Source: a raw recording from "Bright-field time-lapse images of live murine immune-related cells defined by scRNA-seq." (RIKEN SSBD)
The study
The depositors filmed single live mouse cells in bright field, then isolated each with an automated cell picker and profiled it by single-cell RNA sequencing, which gave the cell its type. One set covers three cell lines (T cell, leukemia, hematopoietic progenitor), the other primary blood mononuclear cells.

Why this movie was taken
It is one of many recordings in a collection pairing label-free movies with sequencing-defined cell types; it was not chosen for any event. It shows one cell typed as T cell line, imaged in a mixture of the three lines (inferred from the file name). Greyscale transmitted light, Nikon Ti2-E, 20x objective, one focal plane; there is no reporter, and brightness is optical contrast that depends on focus. 30 frames, 1 min apart, 0 to 29 min. The field is a 32 x 32 µm crop, enlarged 4x (0.08 µm per pixel as shown; original 0.32 µm), with fixed contrast and no frames dropped or averaged. The crop appears re-centred on the cell in each frame (inferred), so travel across the dish cannot be read. No treatment or stimulus is recorded; medium, temperature and substrate are unknown.

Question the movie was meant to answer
What do the outline, size and internal texture of a single T-line cell look like over 29 min, and do they change?

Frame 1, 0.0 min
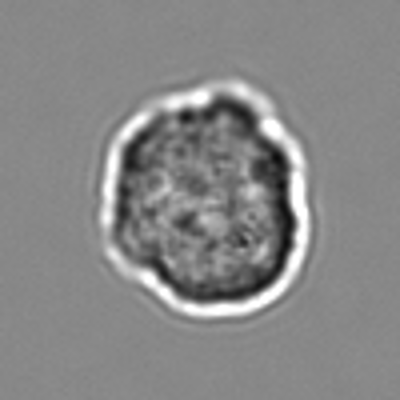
A single T-line lymphocyte sits here unattached to any neighbour, its membrane enclosing granular cytoplasm and a nucleus that bright field does not separate from it. In lymphocytes generally, a thin actomyosin cortex under a folded membrane sets the outline. Where the cortex contracts the surface draws in, and where it weakens or actin pushes outward, a bleb or lobe forms, often within a minute. With frames one minute apart, single protrusions may come and go between images, so the recording mainly tests whether outline, size and internal texture hold steady over half an hour without a recorded stimulus.

At the start the cell looks intact and probably viable: its sharp, continuous refractile edge suggests a sealed membrane, and there is no sign of swelling, shrinkage or fragmentation. It measures about 14 by 17 µm, well above the 6 to 8 µm of a resting blood T cell and in keeping with a growing, cycling line. The cell is not a smooth sphere; shallow notches set off a broad lobe at the top and another at the lower left, suggesting uneven cortical tension, though one frame cannot show whether they are moving. Fine mottling fills the interior, probably organelles, vesicles and chromatin overlapping in one focal plane, with no recognisable mitotic plate or cleavage furrow.

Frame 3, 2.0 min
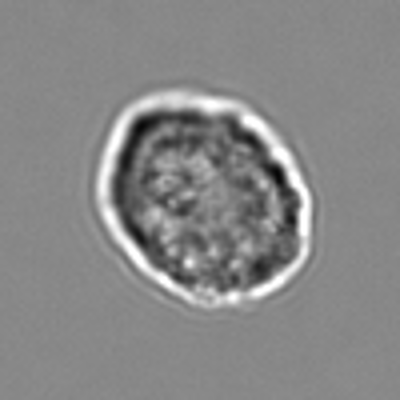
The cell is reshaping its outline from minute to minute while its projected area falls by only about 9% over two minutes, so its cortex is probably being remodelled more than the cell is losing volume. By 1 min the lower-left lobe has gone and that flank is smooth, while a notch has appeared at the upper left and a bulge at the lower right. By 2 min that notch has flattened too, leaving an oblique oval with a scalloped right flank. Lobes replaced within a minute fit local actomyosin contraction and relaxation, which answers the earlier question of whether they move. Between 1 and 2 min the long axis also swings about 30° anticlockwise. The mottled interior matches best after a turn of about 15° the same way, though weakly, so rolling of a loosely held cell may contribute.

The interior has also rearranged: small bright granules, probably vesicles or other organelles, now lie toward the lower side around a smoother central zone. That zone may be nucleus, but a focal shift or rotation could reveal it equally well. The lower margin is finely ruffled, without a detached fragment.

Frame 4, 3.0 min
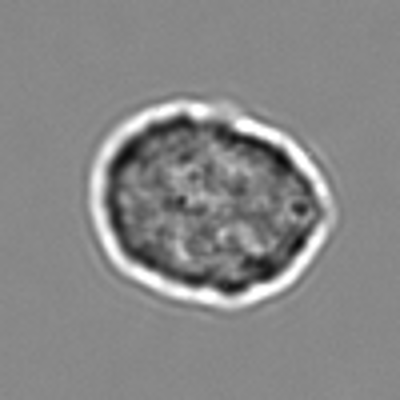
The cell has drawn one side into a blunt point while its long axis swings a further 30° or so anticlockwise, to within about 15° of horizontal, so its cortex is now shaped asymmetrically and the cell may also be turning. Its projected area, about 8% larger, is back near its starting value. The scalloped right flank of a minute ago has smoothed into two nearly straight edges meeting at that tip, while the opposite side stays broadly rounded. Local actin-driven protrusion or contraction of the flanking cortex could produce this. Lymphocytes elsewhere taper when they polarise, but one frame, with travel removed by re-centring, cannot show a front or rear. Rolling could also bring an existing corner into profile. At the upper margin the bright edge gives way to a small, faint bulge, possibly a bleb or membrane fold.

A dark, round body about 1 µm across lies just behind the tip, probably a vesicle, vacuole or lipid droplet. The bright lower granules and smooth central zone are no longer recognisable, which weakens the reading of that zone as nucleus; rotation or focus could explain both changes.

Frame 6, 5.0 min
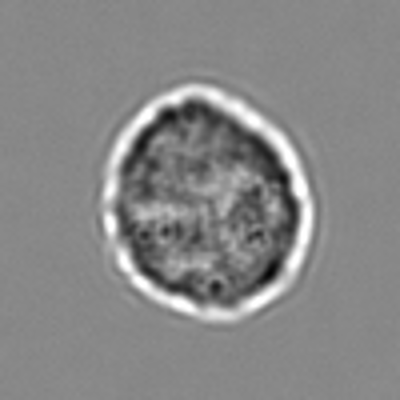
The cell keeps reshaping its cortex, its projected size steady, while its contents turn only slightly. By 4 min it has withdrawn the pointed tip into a smooth arc, while the dark body behind it, if the same, stays close to that margin and shifts about 15° clockwise. That makes local cortical relaxation or retraction likelier than the corner simply rolling out of view. On the opposite upper-left side, shallow lobes with a fainter, broader edge bulge between notches, then are gone by 5 min; blebs or actin-driven folds, which come and go this quickly in lymphocytes elsewhere, would fit.

At 5 min the long axis is nearly upright, having swung about 35° in a minute, yet the mottled interior matches that of 4 min after a clockwise turn of only about 10°. Most of the swing is therefore a change of shape, as cortex contracts on some flanks and relaxes on others. A dark body now sits at the lower margin, roughly 70° around from the earlier one. Since the surrounding cytoplasm did not turn that far, it is probably a different granule brought into focus, among several others now visible, though one vesicle moving through the cytoplasm is not excluded. The outline remains intact.

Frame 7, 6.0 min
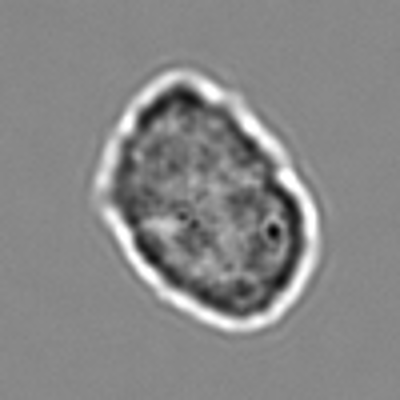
The cell has stretched from a rounder form into an oblique oval, about 22 by 15 µm at its outer edge, with projected area up by about 7%. Redistribution of cortical tension would explain this better than swelling: the flanks draw in, with a new notch on the upper-right side, while a broad lobe extends to the lower right and a small corner juts from the left. Tilting of a non-spherical cell could add to the elongation, and one frame does not establish polarisation.

The interior gives no sign of a large turn in the image plane. The pale streak near the left flank stays roughly in place, and the sharp dark body in the new lobe lies close to an indistinct dark granule already there at 5 min. It is probably that granule brought into focus, while the earlier lower body may be the blurred patch still near that margin.

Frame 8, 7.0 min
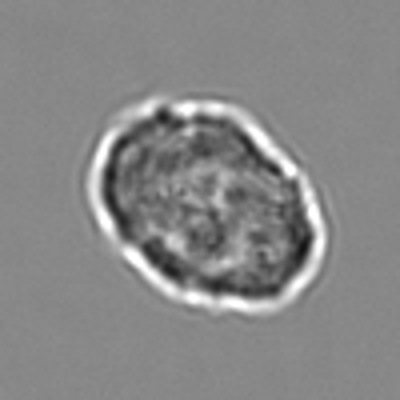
The cell has shortened by about 1.5 µm without widening, its projected area about 6% smaller, as it withdraws the narrow upper apex and fills out the upper-left flank. Local contraction at the apex with relaxation or outward flow beside it would explain part of this. The cell probably also turns: its long axis tilts a little over 20° toward horizontal, the mottled interior matches best after an anticlockwise turn of about 10 to 20°, and the pale streak shifts about 1.5 to 2 µm downward the same way. The notch on the upper-right side barely moves, so the turn is not rigid; that notch was probably remade in place or held while the rest of the cell moved.

At the upper margin a dark spot now interrupts the edge, under a slight, fainter bulge. It may be a cleft or membrane fold between neighbouring lobes, or a granule pressed against the cortex. The sharp dark body in the lower-right lobe is no longer distinct; small, weaker granules lie nearby, so it has probably moved out of focus rather than disappeared.

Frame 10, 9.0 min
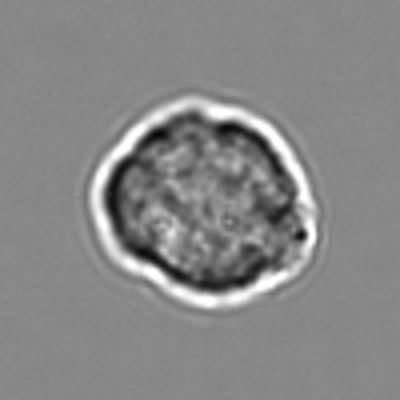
The cell has relaxed from its oblique oval into a rounder form, about 18.5 by 16 µm, and has probably pushed out a bleb at its lower-right margin. The long axis shortens by about 1 µm in each minute; at 8 min several notches scallop the upper surface, and by 9 min the notch at the top has given way to a blunt peak. Projected area falls by about 7%, little enough that shifting cortical tension still explains the reshaping better than volume change.

At the lower right, a pale pocket at 8 min becomes by 9 min a smoother cap with a fine, irregular edge, while the dark rim is broken and bends inward at its base. In blebs elsewhere, membrane lifts off the cortex and fills with cytoplasm within tens of seconds [PMC9337749]. A thin lamella or overlapping fold could look the same. A sharp dark body, possibly a vesicle or lipid droplet, now sits at the cap's outer edge; it cannot be matched securely to an earlier granule. The pale lower-left patch roughly holds its place, so whole-cell turning was probably small.

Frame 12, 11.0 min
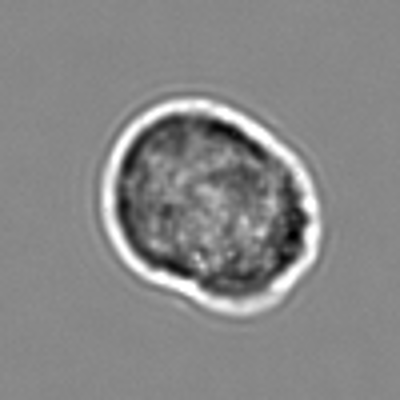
The cell has probably resolved the lower-right bleb without losing it as a fragment, and it now concentrates its surface activity on that side. By 10 min the smooth cap has merged into an almost unbroken, gently angular outline, with a dark rim running beneath its margin again. In blebs elsewhere, actin reassembles under the lifted membrane and myosin pulls it back, which would fit; a collapsing fold could look similar, and the rim is optical contrast, not a direct view of cortex.

By 11 min the upper-left flank is a smooth arc, while the lower-right margin is scalloped and dark, and a new lobe bulges at the bottom beside a notch. Its paler edge and interrupted rim suggest another bleb or fold. Dark material, perhaps including the earlier body, stays near the same right margin, arguing against a large turn. Since lobes occupied the upper left at 4 min, this asymmetry may be passing rather than stable polarity. Projected area remains similar.

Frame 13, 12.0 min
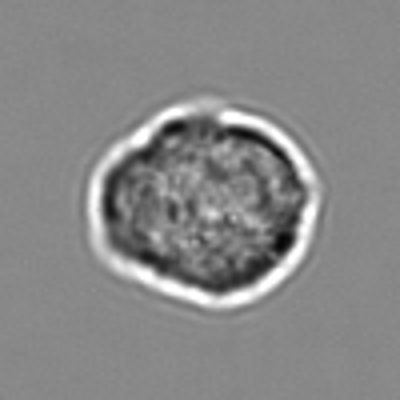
The cell has moved its surface activity to the opposite side, supporting the earlier suspicion that the lower-right asymmetry was passing rather than stable polarity. The smooth upper-left arc of 11 min has broken into two lobes separated by a shallow notch, while the bottom lobe has drawn in to a blunt angle and the scalloped lower-right margin has smoothed. At the top, the bright edge fades and the dark rim is interrupted, ending in a sharp step; this is probably a new bleb or overlapping fold, as at 9 and 11 min.

Simple rolling in the image plane is unlikely to have carried the old lobe there: dark material near the lower-right margin and a dark granule left of centre both stay nearly in place, if they are the same bodies. Local cortical contraction and relaxation fit better, although tilting remains possible. The interior looks more finely granular, which a slight focus change could produce. Projected size is similar, with no sign of net swelling or shrinkage.

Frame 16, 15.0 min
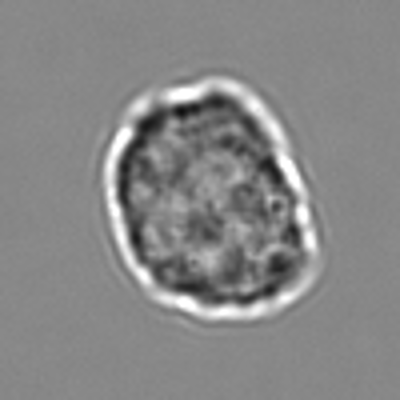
The cell first rounds up, then elongates and spreads within a minute, so its shape is probably alternating between more even and uneven cortical tension. By 13 min it has taken in the upper bleb or fold and the upper-left lobes, leaving a continuous dark rim beneath the top. At 13 and 14 min it is compact and fairly round, about 16.5 µm across, with a projected area about 9% smaller than at 12 min. A cell that rounds up can cover less area at constant volume by becoming taller, so this need not be shrinkage.

By 15 min it has stretched to roughly 20.5 by 16 µm, flattening its right flank between a blunt apex and a lower-right corner, and its projected area jumps by nearly a fifth. Flank contraction pushing cytoplasm toward both ends would explain the shape, and loss of the added height would explain the extra area; a volume gain that fast is unlikely, though height is not measured. Dark material near the lower-right margin, probably the same throughout, hardly moves, which suggests little in-plane turning, but the rest of the interior cannot be matched across this minute, so tilting remains possible. A small ringed body, perhaps a vesicle, appears near the flattened flank, while the interior looks coarser, as a focus change could explain.

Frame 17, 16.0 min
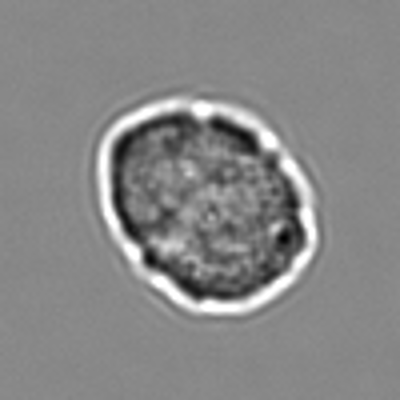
The cell keeps its elongation but shifts its axis about 25° toward horizontal, probably through a modest turn combined with cortical reshaping. It is still roughly 19 by 15 µm, so there is no clear sign of volume change. The blunt apex has sunk into a broad arc and the upper-left flank has filled out, as apical contraction with outflow beside it would produce. However, the lower-right corner has also moved up along the margin, and if the sharp dark body beside it is the dark mass of 15 min, it has moved the same way, which fits a turn of 15 to 20°. It could instead be the ringed body displaced or refocused, so the earlier case against in-plane turning is weaker here.

Small notches now interrupt the rim at the top, upper right and lower left, probably local cortical contractions or membrane folds. The last two face each other, but they are shallow and alone do not indicate cleavage. The finer granularity inside may reflect a focus change.

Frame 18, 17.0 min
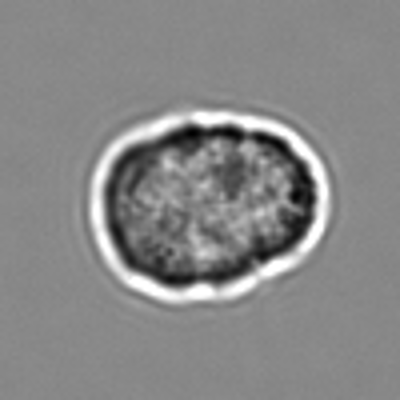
The cell has probably turned about 30 to 40° in the plane, keeping its oval form of roughly 19 by 15 µm, so its long axis now lies almost horizontal. Several features move together: the dark body near the right margin swings upward, the pale patch at the lower left shifts toward the bottom centre, and the two facing notches now appear at the top and bottom. This shared motion favours turning over local reshaping and strengthens the 16 min reading of a modest turn in the same direction. Weak attachment would allow it, though whether medium flow or the cell's own cortical activity drives it is unknown.

Some remodelling accompanies the turn: the right-hand corner rounds off and a small notch or fold appears at the lower right. The facing notches remain shallow, so they do not yet suggest cleavage. A smoother dark patch above centre could be nucleus or a large vacuole, but the broader rim and coarser texture suggest that tilt or focus may have revealed it.

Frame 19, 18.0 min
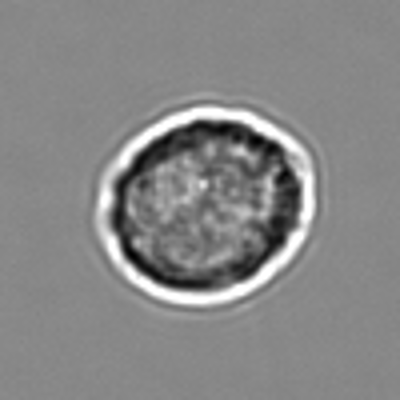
The cell has relaxed back toward a rounder form, about 18 by 16 µm, losing length while barely widening, much as it did at 14 min. More even cortical tension would explain this, and a projected area about 8% smaller could mean the cell is taller rather than shrinking. The facing notches at top and bottom have smoothed away, so they were probably passing cortical folds and not an early cleavage furrow. The mottled interior largely keeps its pattern, matching that of 17 min after a turn of at most about 10 to 20°, so the cell has slowed or paused its turning and has not tilted far.

At the upper-right shoulder, a small grey pocket now separates the dark rim from a thinner bright edge, probably a new shallow bleb or membrane fold. The edge also softens into a slight bulge on the left flank. Just inside the right margin, dark material forms a wider, beaded band, perhaps crowded granules or a tilted surface. The smooth dark patch of 17 min has faded to a faint darker area in about the same place, which leaves its reading as nucleus or vacuole open, and a bright point near the centre may be a vesicle newly in focus.

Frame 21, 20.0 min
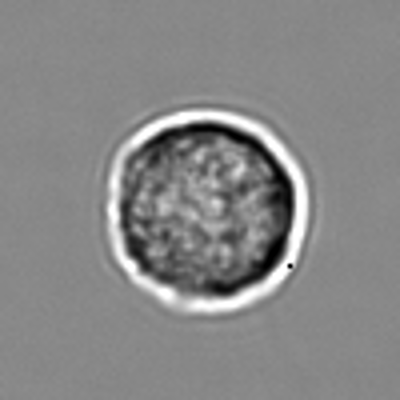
The cell rounds up almost completely, as its cortical tension probably evens out. At 19 min it still has flattened flanks, a lower-left notch and a broad bulge with a paler edge at the top, probably a bleb or fold. The upper-right pocket of 18 min has already gone. By 20 min the top bulge and notch have smoothed away, leaving a near-circle about 16 by 16.5 µm with only a small pale bulge at the lower left. Its projected area is slightly smaller, as at 14 min, so the cell may again be taller rather than shrunken. Rounding also precedes mitosis in other cells, but nothing here shows condensed chromosomes.

At 19 min a fine arc crosses the interior above a paler zone, perhaps part of the nuclear envelope or a surface fold. By 20 min even mottling replaces it, so tilt or focus probably changed too, and turning cannot be measured. The tiny, sharp black dot on the bright edge is probably pixel saturation, not a granule.

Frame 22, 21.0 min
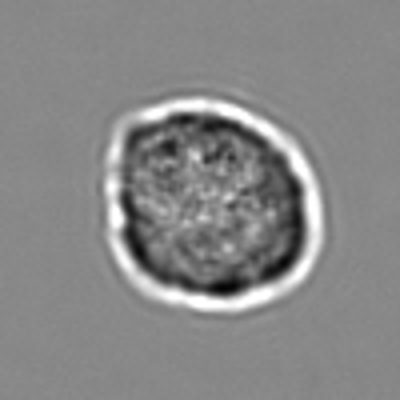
The cell breaks its near-perfect rounding within a minute, probably as its cortical tension becomes uneven again. It stretches obliquely to roughly 19 by 16.5 µm, with a flattened upper-right flank between a blunt corner at the upper left and a fuller lower-right side. This quick reversal makes the 20 min rounding look like another passing phase, as at 14 min, and argues against sustained mitotic rounding. Projected area rises by perhaps 15%, slightly above most earlier values. Flattening or tilting of a cell that had become taller would explain this without swelling, though height is not measured.

At the upper-left corner the bright edge is softer and the dark rim fainter, probably a new bleb or fold, and small notches lie along the left flank below it. The pale lower-left bulge has smoothed away. A dark patch near the upper left may match one seen there at 20 min, which would limit in-plane turning, but finer granularity throughout suggests a focus change and leaves the match uncertain.

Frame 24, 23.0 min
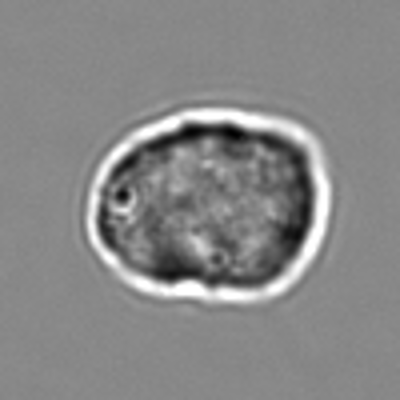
The cell stretches and spreads into an oval, then turns in the plane, so uneven cortical tension and weak attachment probably act together again. By 22 min the softer upper-left corner, taken for a bleb or fold, has filled out into a rounded end, while the lower-left flank has flattened and scalloped as if its cortex contracted. The cell is then about 21 by 17 µm and covers more area than at any earlier time, roughly a quarter more than in its round state at 20 min. Flattening of a cell that had become taller could supply this without swelling. By 23 min it has narrowed to about 20 by 15.5 µm, its area has dropped back by about 6%, and its long axis is nearly horizontal.

From 22 to 23 min, a sharp dark body near the left end and a ringed body near the lower margin, if each is the same structure, both shift around the centre by roughly 25 to 30°, as does the long axis. This favours whole-cell turning, in the same direction as at 17 min. The ringed body, a probable vesicle or small surface fold, also looks smaller and farther inside, so tilt or focus probably contributes. The lower notch remains shallow and one-sided, giving no evidence of cleavage.

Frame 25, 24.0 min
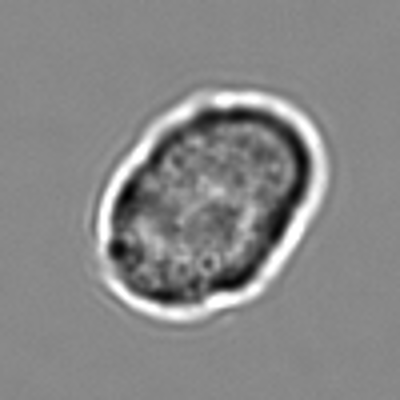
The cell reshapes its cortex again, drawing in its upper-left and lower-right flanks and extending into an oblique oval about 21 by 15.5 µm, with no clear change in projected area. Its long axis swings about 40° within the minute, in the same direction as before, but whole-cell turning may not explain all of this. The dark body near the left end, if the same, moves about 30° around the centre, whereas the ringed body near the lower margin barely moves and even shifts slightly the other way. Local contraction, internal movement or tilt must therefore contribute, unless that ringed body is a different one.

Several ringed bodies, probably vesicles or lipid droplets, now stand out in the lower-left end, where the dark body meets and interrupts the rim. Organelles gather at the rear of polarised lymphocytes elsewhere, but a focus change could reveal the same cluster. A fine arc and pale streak border a smoother zone beside them, possibly nucleus. The shallow flank indentations do not form a cleavage furrow.

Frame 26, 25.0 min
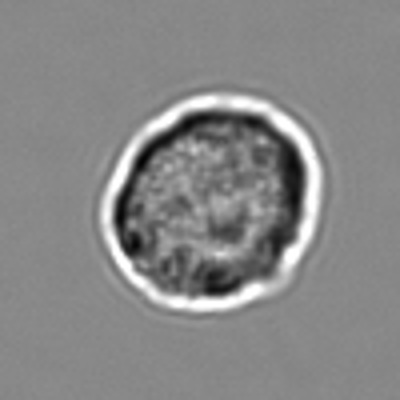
The cell gives up its oblique oval within a minute and rounds to about 18.5 by 17 µm, with little change in projected area. Its cortical tension has probably evened out along the two drawn-in flanks: the upper-left side fills into a continuous arc, and the indented lower-right side bulges outward. This quick loss of elongation weakens the idea that the lower-left end was the rear of a stably polarised cell.

Where the lower-right flank had been flattened, the bright edge now softens between two notches and the dark rim breaks, probably a small bleb or membrane fold. The dark body near the lower left, if the same, keeps its angle around the centre but now lies about 1 µm inside an unbroken edge, so the cell has probably paused its in-plane turning. Blurred dark patches replace the ringed bodies, leaving their reading as vesicles untested. The smoother zone right of centre is still there in nearly the same place, with a pale crescent along its lower and right side, although finer granularity hides its upper arc. Its survival through the change of shape makes a real internal body, possibly the nucleus, likelier than a chance pattern of focus.

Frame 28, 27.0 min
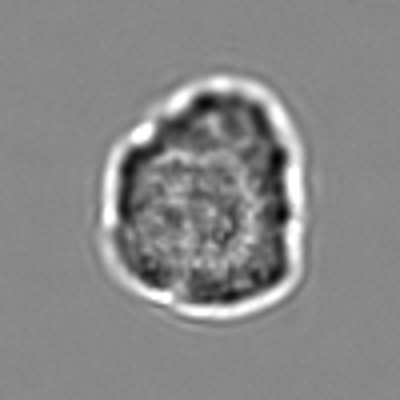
The cell pushes a broad lobe upward as its flanks draw in, stretching to about 19.5 by 16 µm; its projected area rises by about 8% by 26 min and then holds. The flanks go first: by 26 min shallow indentations appear at the upper left and on the right, while the bleb or fold at the lower right has been absorbed. By 27 min the upper-left indentation has deepened into a notch with a broken bright edge, and the right flank is nearly straight. Cortical contraction squeezing cytoplasm into the lobe would explain this order, though tilting could add to it. The indentations are uneven and do not form a cleavage furrow.

The pale crescent of 25 min is still on the right at 26 min, and by 27 min a scalloped pale line there runs on around a granular zone about 10 µm across, leaving different texture in the lobe. This is the clearest candidate yet for the nucleus, since part of its border lasts for several minutes, probably with cytoplasm filling the lobe; focus may have completed the outline. A ringed body and two dark granules seen low in the cell at 26 min are no longer distinct. The remaining mottling matches from minute to minute within about 10°, so the cell has hardly turned.

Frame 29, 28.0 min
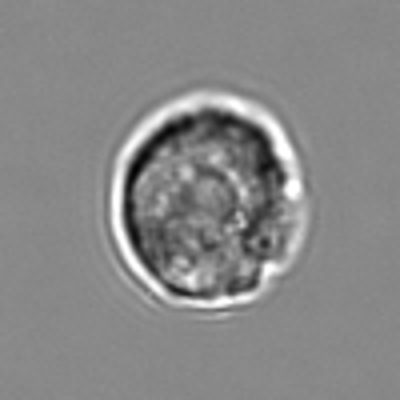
The cell rounds up again and, in the same minute, probably pushes out a broad bleb on its lower-right flank. The upper lobe draws in and the upper-left notch fills to a smooth arc, leaving a body about 18 by 16 µm. Its projected area drops by about 15% within the minute, to nearly the level of the earlier roundings, so added height is likelier than volume loss.

On the previously straight right flank, the edge turns pale between a bright spot and a sharp notch about 6 to 7 µm apart, and the dark rim fades. In blebs elsewhere, cortical contraction raises pressure and cytoplasm pushes membrane out where it is weakly held. A fold could look similar, as at 9 min. A dark granule about 1 µm wide lies at the bleb's base, perhaps carried there or newly in focus.

The 10 µm outline is no longer complete: a pale arc remains, beside a smoother round zone about 4 µm across. The nuclear reading is therefore less secure; that zone could be a nucleolus, a vacuole or part of the nucleus.

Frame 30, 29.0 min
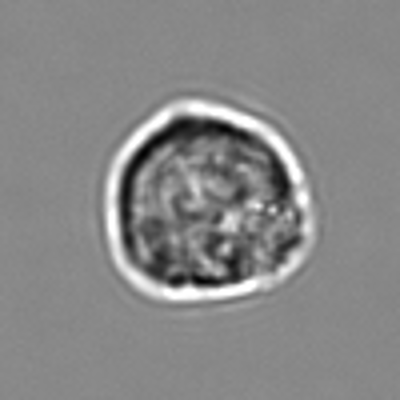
The cell is absorbing the lower-right bleb into its main outline, apparently by filling the cleft beside it more than by pulling the lobe back. The sharp notch has gone, and the lobe now forms a blunt corner continuous with a flattened lower flank. Its edge is still pale, but a short dark rim has returned beneath part of it, as if cortex were reassembling there; an unfolding membrane could look similar. The body, now about 17 by 16 µm with a new blunt angle at the top, shows no clear area change.

Small bright bodies, perhaps vesicles, line up near the bleb's base, where the single dark granule is no longer distinct. Curved streaks replace the smooth round zone, so its nuclear or nucleolar identity remains unsettled.

Over 29 min, the outline changes almost every minute, while projected area swings about 12% either side of its mean, by as much as a fifth in one minute, without a lasting trend. The cell stays intact without dividing or holding a stable polarity; internal texture changes too, but focus and tilt prevent a firm biological reading.

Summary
A lymphocyte's outline reflects its actomyosin cortex, the membrane over it and the pressure of its contents. Uneven cortical tension stretches the cell, and a weak spot can bulge as a bleb. This T-line cell probably worked this way throughout, with no recorded stimulus.

It replaced lobes and notches within a minute (0 to 2 min), formed and withdrew a point (3 to 4 min), and stretched obliquely (5 to 6 min). Bleb-like lobes with pale edges and interrupted rims appeared at 4, 9, 11, 12, 19 and 28 min on different flanks, and the cell absorbed them without visible fragments. It alternated between compact, rounder phases (13 to 14, 18 to 20 and 28 to 29 min) and broader oval ones (6, 15 to 17 and 22 to 24 min). Structures shifting together suggest that it turned in the plane around 15 to 17 and 22 to 23 min, and by a smaller angle from 6 to 7 min, consistent with weak attachment. At other times its axis swung mainly by reshaping, as at 5 min. At 29 min it was still absorbing the last lobe. It stayed intact, did not divide and held no lasting polarity.

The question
The movie answers this partly. The outline is clear: a continuous refractile edge that is lobed at 0 min, oval at 7, 16 and 23 min, and compact with a blunt top at 29 min. It changes almost every minute.

Size is fairly clear. Outer dimensions range from about 17 by 16 to 22 by 15 µm; the first estimate of 14 by 17 µm fits the area inside the bright edge, and the outer edge there is nearer 17 by 19 µm. Projected area ranges from about 213 µm² at 20 min to 268 µm² at 22 min, roughly 12% either side of its mean, without a sustained trend, though height and therefore volume are unmeasured. Three other T-line cells from the collection are smaller but fluctuate in area by a similar proportion.

Texture is the weakest part. Mottling, dark granules, ringed bodies and streaks change visibly, but focus, tilt and turning prevent a firm reading. The best candidate for a nucleus is a zone bordered by a pale crescent that persists from 24 to 27 min, when it is outlined at about 10 µm; it is not secure.

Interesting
1. The cell repeatedly becomes compact, with a projected area about 10% below its mean (13 to 14, 18 to 20 and 28 to 29 min), and it can leave this state in one minute, as at 15 and 21 min. This could be intermittent whole-cortex contraction that makes it taller, followed by flattening. Confidence is moderate to high for the area changes and low for the cause; three episodes cannot establish a rhythm. Test with longer, faster 3D imaging of a membrane dye, with and without myosin II inhibition.

2. Pale-edged lobes recur at different sites and resolve. They may be blebs with local cortex repair, which could let an unattached lymphocyte probe its surroundings, or merely membrane folds. Blebs elsewhere grow within tens of seconds and regain a cortex before retracting [PMC9337749], so one image a minute would miss most of that cycle. Confidence is moderate. Test with LifeAct and a membrane marker at intervals of a few seconds: a bleb should lack cortical actin at first, then regain it.

3. The cell turns in bouts, in the same anticlockwise direction at 6 to 7, 15 to 17 and 22 to 23 min, though a small clockwise turn probably occurred from 3 to 5 min, so the direction is not fixed. Medium flow or the cell's own surface activity could drive this. Confidence is low to moderate, since granules are hard to match. Test by tracking a nuclear dye and surface beads, compared with fixed cells in the same dish.

